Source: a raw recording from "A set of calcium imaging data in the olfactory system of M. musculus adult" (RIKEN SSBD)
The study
Two-photon GCaMP imaging of sensory neuron cell bodies, their axon terminals in olfactory bulb glomeruli, and mitral/tufted cells, comparing activity during nasal airflow and during odors at several dilutions.

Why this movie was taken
It is one of many odor recordings, not chosen for what it shows. A living, tracheotomized adult mouse has GCaMP3 (brighter when calcium rises) in mitral/tufted cells; the structures are inferred to be dendrites in glomeruli. Odor: 'Hex' (hexanoic acid or hexanal) 1:100, for 12 s; name and dilution are inferred from the file label. Artificial sniffing, one cycle per 0.6 s (inferred). No stimulus trace exists; onset at about 55 s is inferred from signal timing in sampled trials. Both panels show the same 342 x 24 µm strip. Top: fluorescence, lightly smoothed. Bottom: dF/F against the 48-53 s mean, with 4 µm blur: black no change, red +30%, yellow +80%, white +150% or more, blue -25%, cyan -50%. Frames are 0.100 s apart, each the mean of 3 scans, covering 48.0-75.9 s of an 81 s recording. No motion or bleaching correction; detector offset not subtracted, so focus drift or bleaching could alter dF/F.

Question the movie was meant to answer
Does mitral/tufted calcium change around the odor exposure, and if so where in the strip, when, and in which direction?

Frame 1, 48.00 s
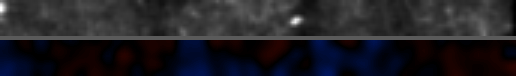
Mitral and tufted cells are the output neurons of the mouse olfactory bulb. Each sends an apical dendrite into a glomerulus, where it branches into a tuft and receives glutamate from sensory axons that, in general, share one odorant receptor. Periglomerular and short-axon cells inhibit the tuft, so an odor can raise or lower a cell's firing depending on how excitation and inhibition balance. GCaMP3 in these cells reports calcium entering through voltage-gated channels and NMDA receptors; it lags and smooths spiking, and reports inhibition only where there is ongoing activity to suppress. Because artificial sniffing continues without odor, airflow alone may drive some baseline activity, since many sensory neurons are mechanosensitive. The coming odor, probably a hexanoic-type ligand, tests how odor input alters that baseline.

Now, about 7 s before the inferred onset, the strip appears to be at rest. Diffuse, mottled GCaMP3 fluorescence fits a neuropil of fine dendrites, and darker gaps may be borders between glomeruli or vessels. Two compact bright spots could be cell bodies, thick dendrites cut across, or overfilled debris; brightness alone does not mean activity. Calcium deviates only weakly from baseline, in both directions and in scattered patches, consistent with noise plus possible sniff-locked fluctuation, with no glomerulus-sized domain clearly active.

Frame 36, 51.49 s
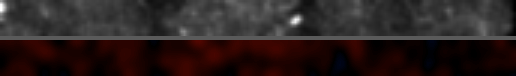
The mitral and tufted tufts are not silent before the odor: their calcium already pulses with the artificial sniff. The neuropil between the two darker gaps, the central patch, rises and falls as a whole every 0.6 s, peaking at about +3 to +10% near 48.4, 49.0, 49.5, 50.2, 50.7 and 51.4 s and dipping to about -6 to -10% between. The far neuropil and the stretch just beyond the bright spot pulse roughly half as strongly and slightly later; the strip's outermost stretch past it hardly pulses, about 1%. In other work, odorless airflow locks sensory axons and mitral and tufted cells to the sniff, at least partly through mechanosensation (PMC7378796), so airflow is the likely drive here.

The central patch changes almost uniformly up to its gaps, and the tissue moves less than 0.1 µm in time with the sniff, so rhythmic tissue movement is an unlikely source. The patch is roughly 85 µm wide, plausible for one glomerulus. Mitral and tufted cells sharing a glomerulus are known to be coupled by gap junctions and glutamate spillover, which may help them pulse together, though this is a guess. The compact bright spots give no sign of activity.

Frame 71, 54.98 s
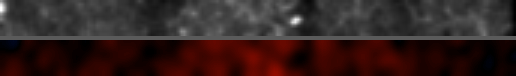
The tufts of the central patch keep following the sniff, which supports airflow as their drive and the patch as one glomerulus. Their calcium peaks near 52.0, 52.6, 53.2, 54.4 and 55.0 s, at +5 to +13%, and dips to about -6 to -12% between, nearly uniformly from gap to gap. The pulse due near 53.8 s almost fails, so not every inhalation drives these cells equally; excitation or periglomerular inhibition may vary from sniff to sniff.

The neighbouring tufts beyond the bright spot pulse in the same rhythm but usually more weakly, up to +8%. The far neuropil sinks to about -4 to -6% for much of 53.4-54.8 s while its small pulses continue; a uniform brightness change would not produce this split, although a local focus shift could contribute. The outermost tufts show almost no pulse and drift within about 5%. At 55.0 s the broad, weak rise is the expected crest of a sniff cycle, at the pre-odor size, so no odor response is evident yet.

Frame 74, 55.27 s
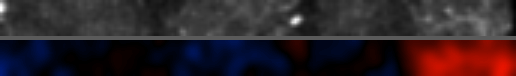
The mitral and tufted tufts at the end of the strip farthest from the compact bright spots have abruptly switched on, probably because the first odor-laden sniff has reached their receptor type. Their calcium is near baseline at 55.17 s, then about 20% above it one frame later across roughly 75 µm. The dendrites brighten in place, arguing against focus drift. Such a synchronous, sharply bounded rise fits one glomerulus, where sensory axons release glutamate onto many tufts and depolarization opens NMDA receptors and voltage-gated calcium channels. Tufted cells, with typically stronger sensory drive, may contribute most of this early signal.

These are the tufts that hardly pulsed with airflow, so sensitivity to this odor and airflow drive do not go together here. The nearer neuropil beyond the bright spot does not join in. The central patch slips to about -4%, but this is the trough due 0.6 s after the one at 54.7 s and no deeper than earlier ones, so it needs no lateral inhibition.

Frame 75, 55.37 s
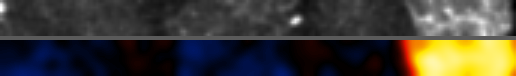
The tufts of the responding glomerulus are now strongly driven: their calcium signal climbs from about 20% to roughly 85-120% above baseline in 0.1 s. So steep a rise probably reflects a burst of spikes invading the tufts, with glutamate from sensory axons amplified by external tufted cells and dendritic coupling. GCaMP3's cooperative calcium binding would steepen it further, so fluorescence need not scale with firing.

Bright, branching strands now stand out from the neuropil, supporting a dendritic source. The darker pockets between them may hold sensory axons or unlabelled cells. Activation spans the visible domain but falls off within about 10 µm at its slanted inner edge, consistent with a glomerular border; the strip's end may cut off the rest.

The adjacent neuropil stays near baseline, so excitation has not visibly spread. The central patch sits about 5% low, in the trough of its airflow rhythm and no deeper than before odor, so lateral inhibition is not visible there.

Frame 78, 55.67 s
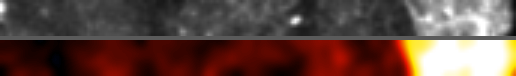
The tufts of the responding glomerulus reach a high-calcium state within another 0.1 s and hold it: most of the domain passes about +150% by 55.47 s and looks nearly the same at 55.67 s. The dF/F display clips there, so a further climb could be hidden. Sustained spiking probably contributes, but GCaMP3's slow decay would also hold the signal up after a brief burst. The border stays fixed, so strong excitation remains confined to this glomerulus.

The other tufts rise far more weakly, and on their sniff schedule: the central patch and far neuropil reach only about +7 to +10%, the size of pre-odor airflow pulses. The neighbouring tufts beside the active glomerulus climb further, to about +13%, above their pre-odor maximum of about +8%. A local peak about 45 µm from the border argues against light scattered from the active tufts alone. Weak odor drive to this neighbour is therefore possible, but one sniff is not enough to establish it.

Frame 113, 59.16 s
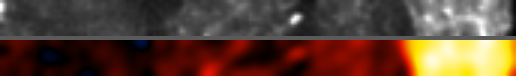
The tufts of the responding glomerulus settle from an initial overshoot into a rhythm locked to the artificial sniff. Their calcium dips only to about +120% at 55.9 s and passes +150% again near 56.1 s. From 57.1 s it falls to about +70% in every cycle, at 57.1, 57.7, 58.3 and 58.9 s, while its peaks ease from about +137% at 56.8 s to +121% at 59.2 s. Each inhalation probably releases a fresh burst of sensory glutamate, with calcium partly clearing between bursts. The early decline probably reflects receptor adaptation, GABAergic and dopaminergic suppression of sensory terminals, or periglomerular inhibition of the tufts; calcium alone cannot separate these.

The neighbouring tufts begin a weaker climb: their sniff-averaged calcium grows from near zero to about +15%, with peaks up to +24-27%, beyond their pre-odor range. They peak about 0.2 s after the strong glomerulus, so scattered light cannot explain them and weak odor drive is likely. The far neuropil reaches +17% near 56.4 s, then returns to small pulses. The central patch keeps its airflow rhythm, between about -4 and +15%. The compact bright spot shifts by about 1 µm from 56.7 to 58 s, so the paired edges beside it, and perhaps fixed streaks in the central patch, reflect tissue movement.

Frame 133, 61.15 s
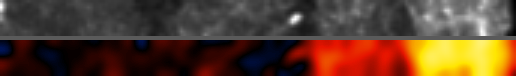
The tufts bordering the strongly active glomerulus respond more and more with each sniff, making a second, weaker odor-driven glomerulus likely. Their peaks run +27, +20, +23 and now about +31% at 61.15 s, across about 65 µm, with troughs near +7 to +12% between; before odor they never passed about +8%. The rise stops at the dark gap beside the bright spot, while the central patch keeps its airflow-sized pulses, peaking at about +6 to +13% and falling just below baseline. The neighbouring tufts peak 0.1-0.2 s after the strong glomerulus, as it is already falling, so scattered light cannot explain their signal. Gradual recruitment could reflect weaker receptor affinity, odor build-up or waning periglomerular inhibition; whether it lasts is not yet clear.

The strong glomerulus keeps its sniff rhythm, swinging between about +65-70% and +113-124%, with peaks no smaller at 61.0 s than two seconds earlier. Its adaptation has slowed, and each inhalation still renews most of its drive.

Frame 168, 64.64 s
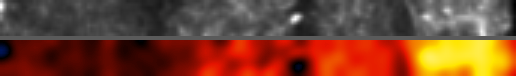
The neighbouring glomerulus's tufts hold and deepen their response, swinging each sniff between troughs that climb from about +18 to +25-30% and peaks of +35-50%, strongest near 62.3 and 63.5 s. This supports sustained odor drive, probably through a receptor with lower affinity for this odor. In other work, weakly responsive glomeruli can recruit input slowly over repeated sniffs, and slow rises occur with hexanoic acid (PMC8059884).

The central patch may be a third, late and weak responder. Until 63.1 s its pulses peak at about +10-13% and fall to near or below baseline; from 63.5 s they peak at +19-24% and fall only to +5-10%. The pulses stay about the same size but ride on a raised level, so something slow has been added to the airflow rhythm. Odor build-up or weakening periglomerular inhibition could do this. The far neuropil lifts at the same moment, to about +17%, so a shared change in airflow drive, brain state or focus is also possible.

The strong glomerulus keeps pulsing, but its peaks ease from about +113% to +95% and its troughs to about +55%, a slow further adaptation.

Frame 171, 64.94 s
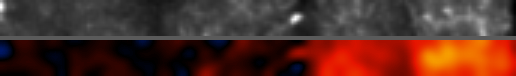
The tufts of the strong glomerulus are between bursts of odor input: their calcium falls from about +90% to +51% within 0.3 s, half a sniff cycle, mostly by 64.84 s. That rate fits GCaMP3 decay with little new calcium entry, as when sensory glutamate release pauses between inhalations. The response itself persists.

The central patch drops in the same interval from about +24% to +4%, its regular sniff trough. Before odor its troughs reached -6 to -12%, so the slow lift noted since 63.5 s is still present, only smaller than the crests suggest. The fall is nearly uniform across the patch and the tissue shows no matching sniff-locked shift, so cleared calcium is a better explanation than movement.

The tufts of the weaker glomerulus, lying between these two, peak only at about 64.74 s and have slipped to about +26%. They are not resisting the fall but following it 0.1-0.2 s later, which argues against a uniform brightness loss. The far neuropil falls to about +3%.

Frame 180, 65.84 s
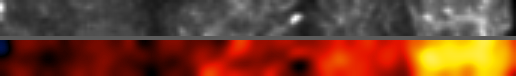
The odor-driven glomeruli continue to follow the artificial sniff cycle. In the strong glomerulus, calcium bottoms at about +45-50% at 64.94 and 65.54 s and returns to about +84 and +93% by 65.14 and 65.74 s. Each rise takes about 0.2 s and the fall is slower, as expected if each inhalation triggers brief glutamate release and calcium then clears. These peaks are below the roughly +120% of 59 s, so adaptation has continued, though slowly. In other work mitral cells adapt to about half their peak within 15 s of steady odor (PMC5719977).

The weaker glomerulus also pulses, between about +19 and +37%, and later: it is near its trough as the strong one rises, then peaks near 65.4 s and again about 0.6 s after that. Its sensory input may arrive later in each inhalation; glutamate drive to different glomeruli is known to vary in onset (PMC8059884).

The central patch peaks near 65.24 and 65.84 s, at about +20%, and falls to about +4% between. Its rhythm is the same as before odor and the tissue does not shift with it, so sniff-locked dendritic calcium is likely. The far neuropil pulses weakly, to about +13%.

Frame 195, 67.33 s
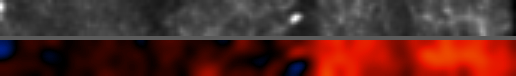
The strong glomerulus keeps following inhalation at nearly constant strength until the last moment. Its calcium peaks at about +86% at 66.3 s and +87% at 66.9 s, with troughs of about +45% between, so its tufts are not losing drive gradually. It has now fallen to about +37% at 67.33 s. That moment matches earlier sniff-cycle troughs but is slightly deeper. It also falls near the inferred 12 s odor end, so odor offset is possible; a missing next peak would be the test.

The weaker glomerulus supports the later-phase reading: its tufts peak at about +36-38% near 65.9, 66.5 and 67.1 s, 0.2 s after each strong peak, and sit near their trough as the strong one rises. Such a delay cannot come from shared brightness or focus changes.

The central patch peaks at 66.3 and 67.0 s, at about +20%, almost together with the strong glomerulus, and falls to +5-8% between, so it remains sniff-locked. The far neuropil pulses at 66.5 s, to +20%, and at 66.9 s, to +14%, so its rise does recur.

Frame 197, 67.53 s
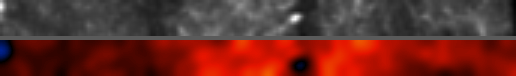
The strong glomerulus has missed a burst of sniff-driven input, which strengthens the case for odor offset. Its tufts should be near a peak, 0.6 s after the one at 66.93 s, yet calcium falls steadily from about +37% to +19%. The timing fits a 12 s odor beginning just before 55.27 s. Sensory glutamate release has probably dropped, leaving GCaMP3 to decay as calcium is cleared; one longer cycle or sudden inhibition would look similar for now.

The central patch gives its next pulse on time: its tufts climb from about +6% to +27% within 0.2 s, first along one side, then across most of the patch. This shows that airflow is still arriving, so a stopped or delayed sniff cannot explain the strong glomerulus's missing burst. The pulse is slightly larger than recent ones of +18-24%; release from inhibition linked to the strong glomerulus could add to it, but the timing needs no off-response. Opposite changes exclude a shared brightness shift. The weaker glomerulus holds near +30%, so the glomeruli do not shut down together.

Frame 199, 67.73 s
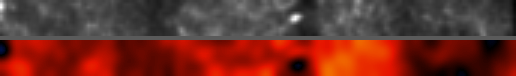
The strong glomerulus has almost emptied of its odor-evoked calcium, which makes odor offset the most likely reading. Its tufts fall from about +20% to +5-10%, with small patches at or below baseline, and no delayed burst appears. Halving roughly every 0.2 s since 67.33 s fits GCaMP3 unbinding calcium as pumps clear it, with little new entry.

The weaker glomerulus instead climbs from about +30% to +40%, filling its domain up to the fixed border. This peak comes one sniff after those at 66.5 and 67.1 s, so inhalation is still driving it. That challenges my lower-affinity explanation, since a less sensitive receptor should lose drive first as odor falls. Airflow-driven input, slower odor clearance or release from lateral inhibition could sustain it.

The central patch crests at about +29% near 67.6 s, its largest pulse so far, and has begun its usual fall, to about +23%. A small off-response riding on the airflow pulse is possible, but one pulse does not show it. The far neuropil pulses to about +20%, within its earlier range.

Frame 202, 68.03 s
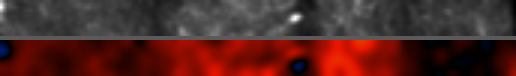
The strong glomerulus has returned to baseline and stays there, supporting odor offset. Its tufts go from about +5-10% to near zero, with patches slightly below, and show no rise by 68.03 s, when a second sniff-timed burst was due. Sensory glutamate release to these tufts has probably almost stopped. The shallow undershoot could reflect lingering inhibition, but is within noise and drift.

The weaker glomerulus now declines from its peak, and unevenly. Its tufts next to the strong glomerulus fall from about +40% to +15%, while those toward the bright spot retain roughly +30%. Light scattered from the strong glomerulus cannot explain this loss, since that glomerulus was already nearly silent at 67.73 s. Dendrites of different cells may lose drive at different rates. The fall also matches a sniff-cycle trough, so a peak near 68.3 s would show whether inhalation still drives them.

The central patch dips, then partly recovers to about +15-25%, while the far neuropil subsides to around +10%; neither shows a clear off-response.

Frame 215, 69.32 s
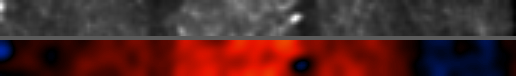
The strong glomerulus has passed from recovery into a shallow undershoot. Its tufts sit roughly 3-5% below baseline across most of the responding domain from 68.7 to 69.32 s, longer than one sniff cycle and still sinking, so my "within noise" reading now looks too cautious. Fatigued sensory terminals or lingering periglomerular inhibition could be suppressing baseline activity; the other domains are not below baseline, which argues against uniform bleaching, but local focus drift, or bleaching of dendrites that were bright for 12 s, remains possible.

The weaker glomerulus delivers the predicted peak, about +43% at 68.3 s, so inhalation still drove it after the strong one fell silent. Its next peak, near 69.0 s, is only about +26%, and it then sinks to +17%, so its drive is now waning.

The central patch keeps pulsing at sniff intervals, to about +21% at 68.2 s, +18% at 68.8 s and +26% at 69.3 s, from troughs near +5% and evenly up to its gap border. The regular spacing and lack of matching tissue movement make glomerulus-wide airflow drive the likely cause. The far neuropil pulses with it, but its peaks shrink from +20 to +10%.

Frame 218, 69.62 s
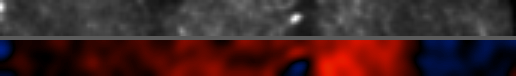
The two glomeruli still active after the odor peak at different moments of the same sniff. Tufts of the central patch lose calcium, from about +26% to +11%, as their airflow pulse ends. Meanwhile the weaker glomerulus climbs from about +17% to +24%, filling its domain between the dark gap and the fixed border. The same order, central patch first and weaker glomerulus 0.1-0.3 s later, followed the central peaks at 67.6, 68.2 and 68.8 s, so different response latencies to one inhalation are plausible. Airflow or residual odor could supply the drive.

This peak comes one sniff after the weak one near 69.0 s and is of similar size, so the weaker glomerulus still answers each inhalation, though with smaller pulses than at 68.3 s. Lateral inhibition between the patches remains a guess.

The central fall is the ordinary falling phase of a pulse and is spread across the patch; the negative edge beside the compact spot is local tissue movement and need not affect it. The strong glomerulus stays about 5% below baseline, extending its undershoot without any new burst.

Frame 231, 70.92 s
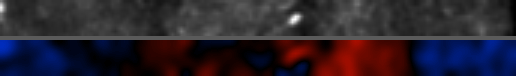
The mitral and tufted tufts of the weaker glomerulus keep pulsing after odor offset, but their drive is fading. Their calcium dips to about +20% at 69.8 s, peaks at +28% near 70.3 s and again at only about +20% near 70.8 s, then sinks to about +13% by 70.92 s. A peak still arrives with each inhalation, but each is smaller than those at 67.7 and 68.3 s.

The central patch again leads, reaching about +17% at 70.0 s and +14% at 70.6 s, each 0.2-0.3 s before the weaker glomerulus. The far neuropil pulses once more, to +16% at 70.1 s, then loses its next pulse. A common airflow input could recruit all three, with different delays.

The strong glomerulus joins none of these pulses and sinks from about 5% to 9% below baseline, deepening an undershoot now more than 2 s old. Lasting suppression, local focus drift or bleaching could explain this. At 70.92 s the central patch is near a sniff trough, so much of the low level there is phase. The far neuropil's fall to about -4% is less easily explained that way and comes as the tissue begins a slow sideways drift, so focus may contribute.

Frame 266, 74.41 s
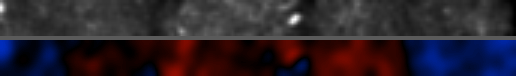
The weaker glomerulus is losing its after-odor drive. Averaged over each sniff, its calcium falls from about +15% at 71 s to +6% at 74 s, with peaks shrinking from +25% at 71.4 s to about +10%. Residual odor clearing is a plausible explanation; since airflow presumably continues, airflow alone would not obviously fade.

The central patch takes a different course: its tufts keep pulsing at every sniff, to about +9 to +18%, from troughs near baseline. The pulses are as large as before odor, so airflow drive to this patch is undiminished. Its average stays roughly 5-10% up, slightly above the pre-odor level.

The strong glomerulus stays about 8-9% below baseline, now without recovery. Meanwhile the tissue drifts sideways by about 1 µm and starts back, without changing this level, so lateral movement is not its cause; a change in depth or bleaching is harder to exclude. Its tufts carried a faint airflow ripple of about 1-1.5% before odor, and now show 0.4% or less, although the central patch still pulses fully. Such a loss is hard to obtain from dimming alone and favours suppression of baseline input, though the ripple was always small.

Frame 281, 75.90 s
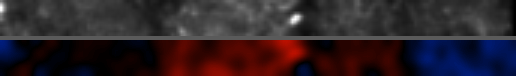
The central patch goes on pulsing with the sniff about 8 s after the inferred odor offset, so airflow is probably enough to drive its tufts. Their calcium is near baseline at 75.0 s, reaches about +17% from gap to gap at 75.4 s, falls just below baseline by 75.7 s and is back at about +11% by 75.90 s. The pulses resemble those before and during odor in size and spacing, so they are no sign of odor. What did change was the slow level beneath them, which rose late in the odor and has now nearly returned, so a weak third odor response remains possible but unproven. The patch falls as a whole without matching tissue movement, so calcium clearance explains it well.

The weaker glomerulus is only about 1-11% up and again lags, peaking near 75.7 s when the central tufts are low. The strong glomerulus stays about 8-9% below baseline, over 7 s after its undershoot began, and does not pulse; lost baseline input is favoured by the missing airflow ripple, but focus drift or bleaching may contribute to the offset. The secure odor effect is therefore its large, confined excitation, with the weaker neighbour a probable second responder.

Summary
Mitral and tufted cells collect sensory glutamate in glomerular tufts, under periglomerular inhibition; GCaMP3 reports the resulting calcium slowly and indirectly. Before odor, calcium already pulsed at the 0.6 s sniff period, by about ±7% in a central patch and half that beside it, but only about ±1% in the domain that would respond most. Odorless airflow is known to do this (PMC7378796). At 55.27 s that domain, probably a glomerulus, switched on, passing +150% by 55.47 s. From about 57 s it swung with each sniff, from about +70% to +128% at first and +45% to +87% near 66 s, consistent with adaptation or inhibition. Adjacent tufts, probably a second glomerulus, grew gradually from the first sniffs to peaks of +35-50%, about 0.2 s later in each cycle. The strong domain missed its burst at 67.53 s, reached baseline by 68.03 s and then sank to about 8-9% below it. Its neighbor kept pulsing, then faded over about 5 s. The central patch kept pulses of constant size throughout, on a level raised by 10-20% late in the odor and just after.

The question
Largely answered, within the limits of inferred timing. Calcium clearly rises in one domain at the end of the strip farthest from the bright spots: absent at 48.00 s, saturating the display at 55.67 s, still strong at 65.84 s and gone by 68.03 s. Its sharp border and in-place brightening of dendrites exclude simple drift. The neighboring rise is a probable second response, building through the odor and outlasting it. Three other recordings of this odor and field show the same sequence, including the neighbor's persistence and the central patch's late lift. The central pulses themselves are not an odor response: they precede it, and tissue movement in time with the sniff is below 0.1 µm. The slow lift may be a weak one, or shared drift. No suppression is visible during odor; central dips are sniff troughs. Afterward the strong domain falls 8-12% below baseline in all four recordings. Without a stimulus trace or odor-free trial, odor timing and identity remain inferred.

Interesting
1. Odor changes when tufts fire within a sniff as well as how much. Before odor the strong domain's faint pulse trails the central patch by about 0.1 s; during odor it leads by about 0.05 s, while the neighbor's lag grows from about 0.06 to 0.1 s, in all four recordings. The lag between strong domain and neighbor is secure; the strong domain's shift is less so, because its pre-odor pulse is only about 1%. Receptor latency or inhibition could set it; glutamate drive is known to vary in onset between glomeruli (PMC8059884). Record airflow, average many sniffs, and block GABA receptors locally.

2. The weaker domain builds slowly, peaks at +41-43% at 67.7 and 68.3 s as the strong one empties, and fades over seconds. Slow odor clearance, release from inhibition or airflow drive could sustain it. Slow rises and slow returns also occur in glutamate input itself (PMC8059884), so inhibition is not required. The persistence is secure; the mechanism is a guess. Measure odor at the nose, compare air-only trials, and silence the strong glomerulus optogenetically.

3. The strong domain stays about 8-9% low for seconds and loses its 1-1.5% airflow ripple, while the central patch pulses fully. Between the successive recordings its brightness relative to the far neuropil recovers, so permanent bleaching is unlikely. Fatigued sensory input is a candidate: longer odor exposure elsewhere depressed glomerular responses for minutes, through reduced peripheral input (PMC4585128). Confidence is moderate; focus drift may add to the offset. Use a calcium-insensitive reference label, longer recordings, and simultaneous imaging of sensory terminals.

